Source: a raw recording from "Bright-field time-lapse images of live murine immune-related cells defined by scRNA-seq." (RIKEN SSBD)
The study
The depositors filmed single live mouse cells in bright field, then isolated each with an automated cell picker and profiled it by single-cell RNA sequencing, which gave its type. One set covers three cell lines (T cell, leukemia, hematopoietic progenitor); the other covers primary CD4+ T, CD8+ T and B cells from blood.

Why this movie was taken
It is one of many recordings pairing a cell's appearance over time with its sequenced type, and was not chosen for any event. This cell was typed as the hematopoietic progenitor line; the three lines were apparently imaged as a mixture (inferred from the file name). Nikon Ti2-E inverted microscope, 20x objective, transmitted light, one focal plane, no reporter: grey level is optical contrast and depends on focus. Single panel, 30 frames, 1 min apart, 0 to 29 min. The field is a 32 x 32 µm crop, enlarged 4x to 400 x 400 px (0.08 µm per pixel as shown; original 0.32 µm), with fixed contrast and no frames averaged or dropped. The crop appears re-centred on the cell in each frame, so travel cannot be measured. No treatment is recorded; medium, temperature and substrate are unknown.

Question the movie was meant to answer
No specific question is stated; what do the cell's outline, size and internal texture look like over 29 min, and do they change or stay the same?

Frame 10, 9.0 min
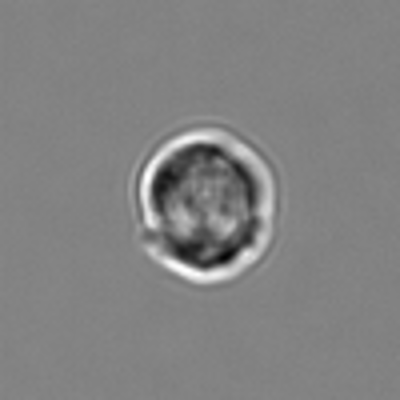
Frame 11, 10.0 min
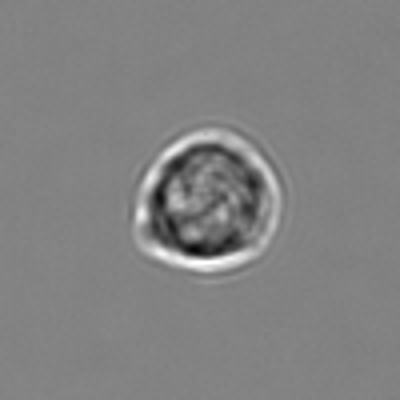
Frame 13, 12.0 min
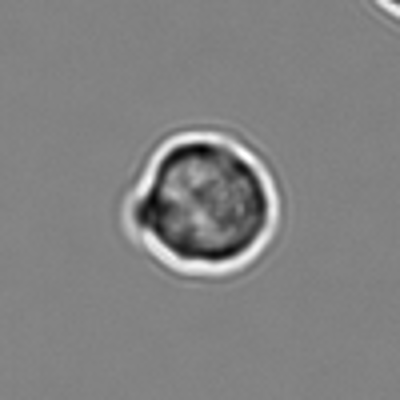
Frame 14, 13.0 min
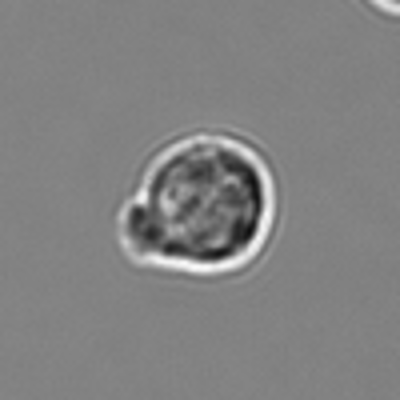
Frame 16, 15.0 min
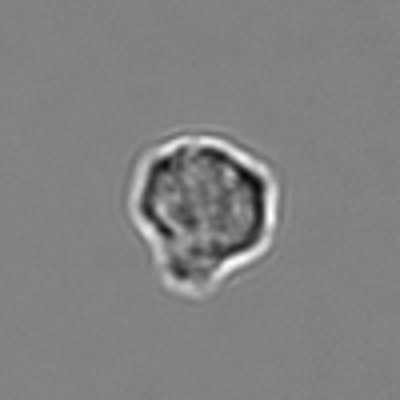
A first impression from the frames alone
The lobe stays within one sector of the cell for about 20 min, as if the cell keeps one rear-like side. The notes treat the lobes as recurring at shifting sites. Over the whole movie, the small projection (9 min), nub (12 min), lobe (13-15 min), flush patch (16 min), tail (18 min), gap (20 min), dense clump under a corner (21 min), lobe (22-25 min), tail (26-27 min) and final blunt lobe all stay on the same side. By eye they wander back and forth within a sector of roughly 110 degrees. Flush stages at 16, 20 and 21 min are followed by a lobe on that side, not opposite. Independent blebs should sample the whole margin. A lasting cortical specialisation (uropod-like rear, ezrin-rich cap), a point of adhesion or an outside directional cue would explain it. Slow rolling of a single weak patch is a simpler alternative.

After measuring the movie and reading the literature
A cell's bulge keeps to one side
In one mouse blood-progenitor-line cell the largest bulge was on the same broad side in 19 of 21 one-minute frames, but the movie cannot show whether a new bulge returns to that side by rule, or whether that side is a true cell rear.

The claim that matters, that a lobe which disappears comes back on the same side, is not established. There are only three or four lobe bouts, in one cell. Treated as units, their clustering gives P = 0.06-0.21 on automated angles and 0.02-0.08 on an unblinded eye trace. Two of three measures say that the lobe returned within 24 deg across the two gaps; the third says about 50 deg. An outline-independent marker of a patch pointed elsewhere. Needed but impossible here: labels for a rear cap, travel, sub-minute sampling, and neighbours from plate 6.

What is seen is a frame-by-frame bias. This small, round mouse hematopoietic-progenitor-line cell makes a lobe or tail from about 9-10 min. Its tallest bump then lies on the image left to lower left in 19 of 21 frames by one outline method and 17 of 21 by another, against 2 of 9 and 3 of 9 earlier. Site choice afresh every minute is excluded (0 of 5000 simulations). It is not exclusive: 18 of 48 bumps lie outside the sector, seven at least 1 um tall, and one frame has no main direction. The clean onset depends on method.

No anchored pole is required. By eye the lobe wanders about 24 deg per minute, and a random walk with those steps stays as confined in 37% of runs. On automated angles a noiseless walk fits poorly (P = 0.03), but drift with noise and a fixed direction with noise tie. A slowly drifting lobe-forming region is my preferred account; chance bouts, a uropod-like rear, local bleb memory and an outside cue remain.

Repeats are weak. Of five other cells, one passes the same test, a progenitor-line cell with a bead-like body and spike, a different structure; two other progenitor-line cells, a T-line cell and a leukemia cell do not. The T cell has a one-sided notch by eye and by dipole in a post hoc window, and the leukemia outline is self-similar in part of its movie.

Could processing make it? Nothing is averaged or dropped, and no consecutive frames are identical. Re-centring shifts the cell without rotating it, so it hides travel but should not create a lobe (inference). A 4x enlargement blurs small bumps. A faint second ring lies at lower right in some frames, away from the lobe. The single plane misses lobes pointing up or down.

The record is silent on protrusions and no paper was found. Spontaneous leukocyte uropods are known (PMC7010256), as is asymmetric flotillin in primitive hematopoietic cells (PMC2794375). What remains new is one lobe-angle record from one cell.

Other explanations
1) Separate lobe bouts, each lasting minutes, that fell on the same side by chance, about 15%. For: bout-level P mostly 0.06-0.21. Against: eye trace with 4 bouts 0.02; short shift across gaps (0.018 by two of three measures). 
2) True leukocyte polarity (uropod-like rear), about 15%. For: leukocytes form uropods spontaneously (PMC7010256); tail-shaped lobes at f19 and f27-28. Against: travel unmeasurable, no marker, bumps elsewhere. 
3) Local bleb memory or concave flanks, about 10%. For: Dictyostelium blebs favour concave membrane (PMC5532237). Against: nucleation not resolved at 1 min. 
4) Outside cue, adhesion or flow, about 10%. Anchored fit ties with drift; no same-plate neighbour or uncropped data. 
5) Fresh random site each minute: rejected as above. 
6) Whole-cell rolling: undecided and could underlie the drift; interior best-rotation correlation 0.42 for consecutive frames v 0.37 for frames > 8 min apart, though a synthetic 30-deg turn is recovered. 
7) Image artefact: see full report; unlikely to make the lobe.

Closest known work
Nearest opened: PMC7010256 (passages read): time-lapse of human CLL cells, a fraction spontaneously polarized with a uropod at the rear, citing the same group's work on human HSPCs. Same: one-sided shape in unstimulated blood cells. Differs: human, CD50/CXCR4 stained, migration tracked, no lobe-angle statistics. Left as new: only a per-minute lobe-angle record in one mouse progenitor-line cell; no new mechanism. 
PMC2794375 (opened): flotillins pre-assembled asymmetrically in lymphoid, myeloid and primitive hematopoietic cells and at uropods; differs: fluorescence and chemokine; whether the pre-assembled site becomes the uropod is left open there. 
PMC2808253 (opened): nocodazole-treated T cells lose a stable uropod and bleb while ERM proteins still cluster; differs: drug, T cells, markers. 
PMC4328143 (opened): zebrafish progenitors switch from blebbing to one stable polar bleb, also in suspension at uniform LPA; differs: species, stimulus, invariant shape. 
PMC5532237 (opened): geometry sets bleb sites in Dictyostelium; a rival mechanism. 
PMC3619129, PMC7028084 (abstracts only, not opened): ERM/flotillin uropod formation; blebbing in Arp3-reduced T cells.

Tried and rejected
Outer-mask outline smoothed the lobe; kept as a second estimate. Ring outline failed on weak-halo plate4_15 (contours cut into the cell), so that movie is judged by mask only; main was therefore rerun by mask for a like-for-like comparison. Halo dimness and interior darkness did not mark the lobe. Texture rotation passed its positive control but was unusable at 1-min spacing. Drift-versus-anchor model comparison tied; an OU fit (negative log-likelihood 88.9) had a sub-minute relaxation time and zero noise, degenerate at this sampling, so not interpreted. The frame-level p-values were first read as showing recurrence; the bout-level test withdrew that.

